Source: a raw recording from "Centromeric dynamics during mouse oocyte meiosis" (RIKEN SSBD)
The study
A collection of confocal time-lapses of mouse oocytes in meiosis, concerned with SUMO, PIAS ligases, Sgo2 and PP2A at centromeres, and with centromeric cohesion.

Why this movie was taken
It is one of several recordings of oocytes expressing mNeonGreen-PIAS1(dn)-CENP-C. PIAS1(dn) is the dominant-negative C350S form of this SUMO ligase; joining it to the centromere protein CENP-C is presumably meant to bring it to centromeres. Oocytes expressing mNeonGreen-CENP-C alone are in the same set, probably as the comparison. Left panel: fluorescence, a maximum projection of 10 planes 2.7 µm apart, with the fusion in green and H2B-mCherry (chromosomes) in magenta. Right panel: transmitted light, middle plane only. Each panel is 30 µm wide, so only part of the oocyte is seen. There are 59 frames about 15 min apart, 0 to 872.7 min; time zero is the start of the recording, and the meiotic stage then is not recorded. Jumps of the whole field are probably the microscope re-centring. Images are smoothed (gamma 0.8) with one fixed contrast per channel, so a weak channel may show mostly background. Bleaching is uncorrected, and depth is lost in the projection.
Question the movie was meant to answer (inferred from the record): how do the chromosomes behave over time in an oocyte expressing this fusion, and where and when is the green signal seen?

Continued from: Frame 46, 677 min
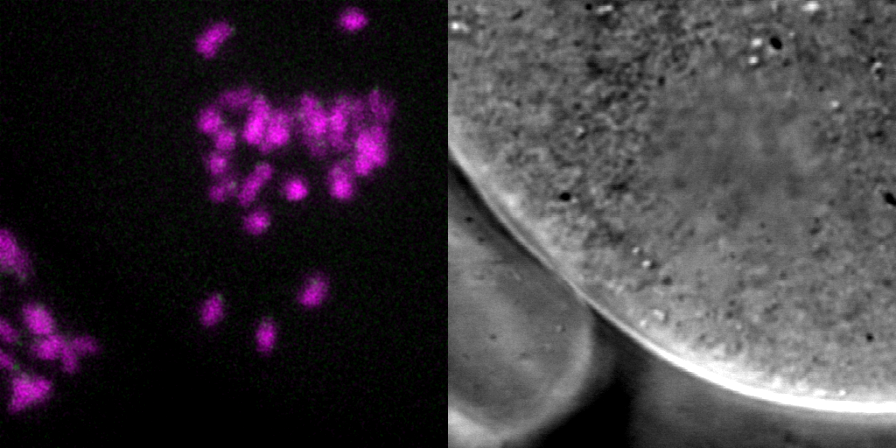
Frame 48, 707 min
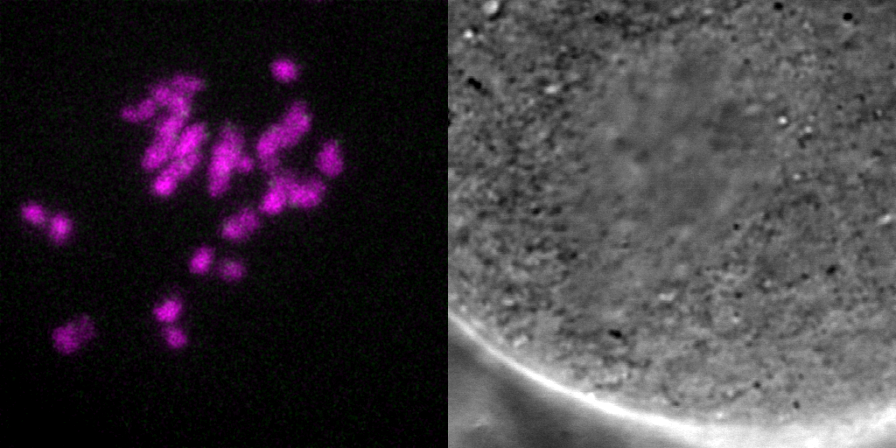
The oocyte remains in prometaphase II and is losing order in its chromosome band again. At 692 min the band was still intact, about 14 µm long, with at least three bodies beyond one side and four beyond the other, which supports partial congression between two poles. By 707 min it had opened into separate clusters, and about seven bodies now lie on the cortical side, against one visible on the other, where cropping may hide more.

Many chromosomes in the remaining band have become parallel rods, some nearly 5 µm long, pointing roughly toward the stragglers. The spindle has probably tilted and is pulling chromosomes along its axis, so it still generates force. The rods could be stretched dyads or chromatids trailing their arms.

Several cortical-side bodies lie in twos about 2 µm apart. Separated sisters would look like this, but so would splayed dyad arms. Such uneven scattering does not resemble anaphase II. PIAS1(dn)-CENP-C persists in tiny spots, but not clearly enough to assign sister centromeres to each body, so it cannot settle the question.

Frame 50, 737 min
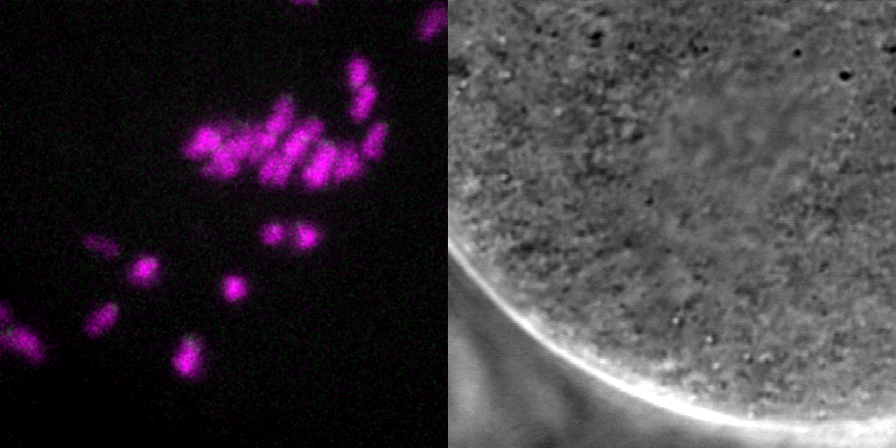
The oocyte remains in prometaphase II but has restored its chromosome band, so the disorder at 707 min was another temporary loss of alignment. The clusters were closing up by 722 min and now form a strip about 14 µm long. Many chromosomes in it are parallel rods crossing the strip obliquely, as expected if a bipolar spindle pulls both ends. The granule-poor zone surrounds the band, which supports this.

About seven small bodies still lie on the cortical side and a few on the other, so alignment improved without recovering the stragglers. Several sit in granular cytoplasm outside the visible clear zone and may have lost useful spindle contact. Some of the twos now look farther apart, which would suit single chromatids better than splayed dyad arms, although identities are uncertain across 15 min. One possibility is partial cohesion loss, with intact dyads holding the band and free chromatids scattering. PIAS1(dn)-CENP-C gives only faint flecks at some rod ends. The chromosomes beyond the cortex probably belong to the polar body.

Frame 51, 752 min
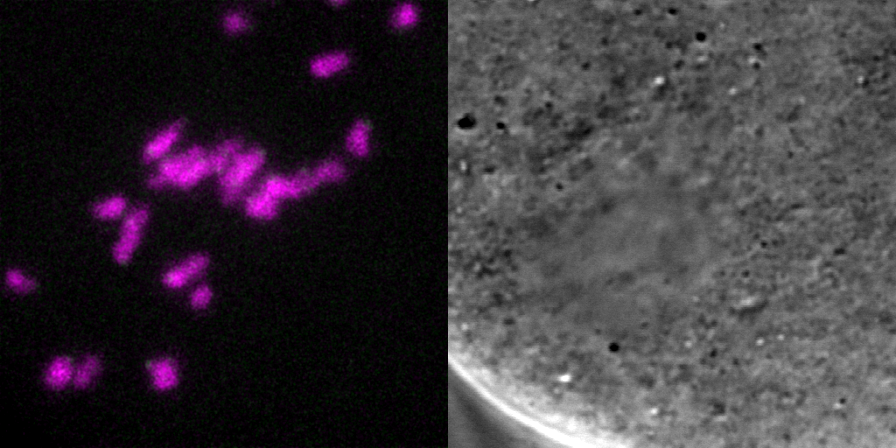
The oocyte remains in prometaphase II, and the chromosome band restored at 737 min is loosening again. It is still about 14 µm long but has split into unequal clusters, with one end strung into a thin chain and a rod coming free at the other. About eight bodies lie on the cortical side and four or five opposite. With stragglers on both sides and a band still between them, this is not a clean anaphase II.

Beside the band, the granule-poor zone now lies mostly on its cortical side and contains four stragglers, including rods 3-4 µm long. The spindle has probably tilted or slid relative to the band, though transmitted light shows only the middle plane. So the 737 min idea of lost spindle contact may hold only for bodies nearest the cortex, still in granular cytoplasm. Two of those lie about 2 µm apart, again fitting separated sisters or one splayed dyad. PIAS1(dn)-CENP-C gives only faint edge flecks, and the clusters still prevent a count, so cohesion remains unresolved.

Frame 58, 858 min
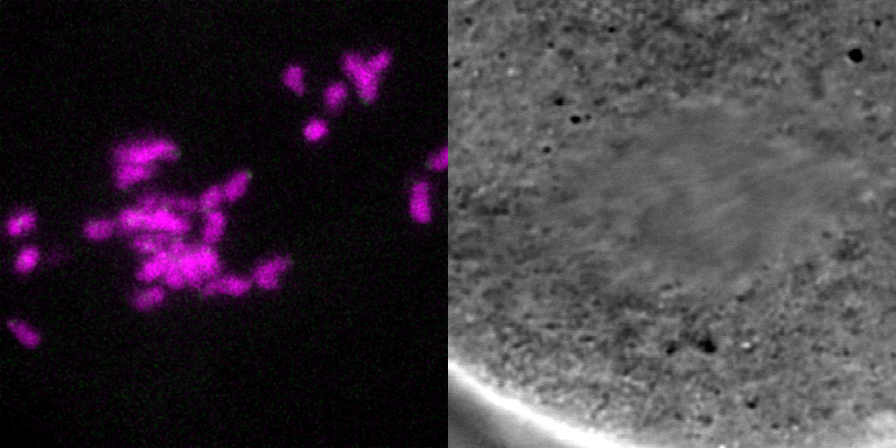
The oocyte briefly formed its most orderly meiosis II band, then lost it again. At 767 min many short rods lay side by side in a strip about 14 µm long. By 782 min they had lengthened or slid apart along a shared oblique axis, staying staggered through 828 min before bunching into the present irregular cluster, about 14 by 12 µm.

A large oval clear zone persists, with faint striations running roughly along the rods, so a bipolar spindle probably still pulls. The cluster sits toward its cortical end. About six bodies or groups lie beyond it on the opposite side, two near the zone's tapered end, and three toward the cortex, where cropping hides more. Chromosomes held by one pole would lie this way.

Rare PIAS1(dn)-CENP-C flecks mark outward rod tips, consistent with centromeres leading poleward. Normal mouse oocytes hold aligned dyads in metaphase II arrest; this one may be arrested without stable alignment. Sister separation remains likely but unproven.

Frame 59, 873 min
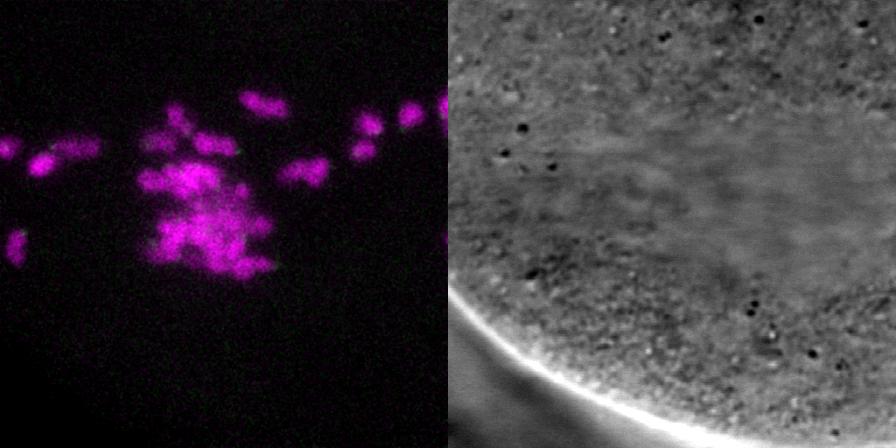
The oocyte ends the recording still in meiosis II without stable alignment, although its chromosomes have regrouped into a thick, steep band about 12 µm long. The rods and the clear zone's striations have turned together and now run across the band, as expected of a bipolar spindle that rotated with its chromosomes, or with the whole oocyte. Stragglers remain on both sides, four cortical and about six opposite, some strung out along the spindle axis. Two small bodies lie under 2 µm apart, again fitting separated sisters or one splayed dyad.

The few PIAS1(dn)-CENP-C flecks mark rod tips facing the far pole, which supports centromeres leading poleward.

Over more than seven hours since prometaphase II began, the band has repeatedly formed and loosened with no clear anaphase II. An oocyte expressing CENP-C alone instead kept about 20 bodies, dyads by number and marked by CENP-C foci, in one group 12-15 µm across for about six hours, so this disorder is not the inevitable result of extra CENP-C or imaging. Two other fusion oocytes also left stragglers. Partial loss of sister cohesion would explain this, as would faulty attachment. Without a chromatid count the mechanism is not established, and a few oocytes only suggest that the fusion is responsible.

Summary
An oocyte divides twice without an intervening S phase: arm cohesion holds homologues together until anaphase I, and protected centromeric cohesion holds sisters until anaphase II. This oocyte began in prophase arrest with chromatin around its nucleolus, and its germinal vesicle broke down by 15 min. Bivalents condensed by 45 min, spread over a probable microtubule ball by 75-90 min, and shared an axis by 150-181 min, suggesting a bipolar spindle. They congressed loosely, then homologues separated between 331 and 346 min. The retained set clustered at 376-406 min and scattered into prometaphase II by 436 min without re-forming a nucleus. The other set probably entered the first polar body, where condensed chromosomes were visible from 482 min and again at 677 min. From 436 to 873 min the chromosomes in the oocyte repeatedly gathered into a band and lost order, always with stragglers. A clear, striated zone suggests that a spindle persisted, but no clear anaphase II occurred.

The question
The movie answers it largely. Meiosis I ended in separation (331-346 min), whereas meiosis II never reached stable alignment (436-873 min). Small bodies lying in twos and scattered stragglers suggest partial loss of sister cohesion. Free bodies in meiosis II carried a median of about two-thirds of one-twentieth of the set's H2B, against about a full share for free bivalents in meiosis I. Overlap still prevents a chromatid count, and faulty attachment remains possible. PIAS1(dn)-CENP-C was weak and mostly cytoplasmic at 0 min, coated whole chromosomes at 15-75 min and became enriched at tips by 120 min; spots at opposite bivalent ends (181 min) fit centromeres. It returned to chromatin briefly around telophase I, peaking at 406 min, then remained as tiny spots. A CENP-C-alone oocyte held a compact meiosis II group for about six hours, while two other fusion oocytes left stragglers. This suggests, but does not prove, that PIAS1(dn) causes the defect.

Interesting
1. The fusion lacked centromeric foci in the germinal vesicle, where CENP-C alone is bright, then coated chromosomes after envelope breakdown. CENP-C alone also coats arms then and at telophase I, so arm binding probably follows low CDK1 or excess CENP-C rather than PIAS1. The missing nuclear foci are fairly certain, their cause is not. Test nuclear import with an added localisation signal, match expression, and use a centromere marker.

2. Anaphase I began about 5.5 h after envelope breakdown, from a loose, staggered band. Two other fusion oocytes took about 5-7 h; CENP-C alone took nearly 10 h in one and at least 6 h in another. The checkpoint may be weakened, but my confidence is low. Time more oocytes from breakdown, with Mad2 imaging, securin or cyclin B reporters, and a nocodazole challenge.

3. Alignment failed far more persistently in meiosis II than in meiosis I, when stragglers rejoined before anaphase. A property lost around anaphase I, such as centromeric cohesion or kinetochore function, could explain this. The contrast is clear, but its cause is uncertain, and phototoxicity could contribute. Count chromatids in spreads just after anaphase I, stain Rec8 and Sgo2, image microtubules and kinetochores, and vary light exposure.

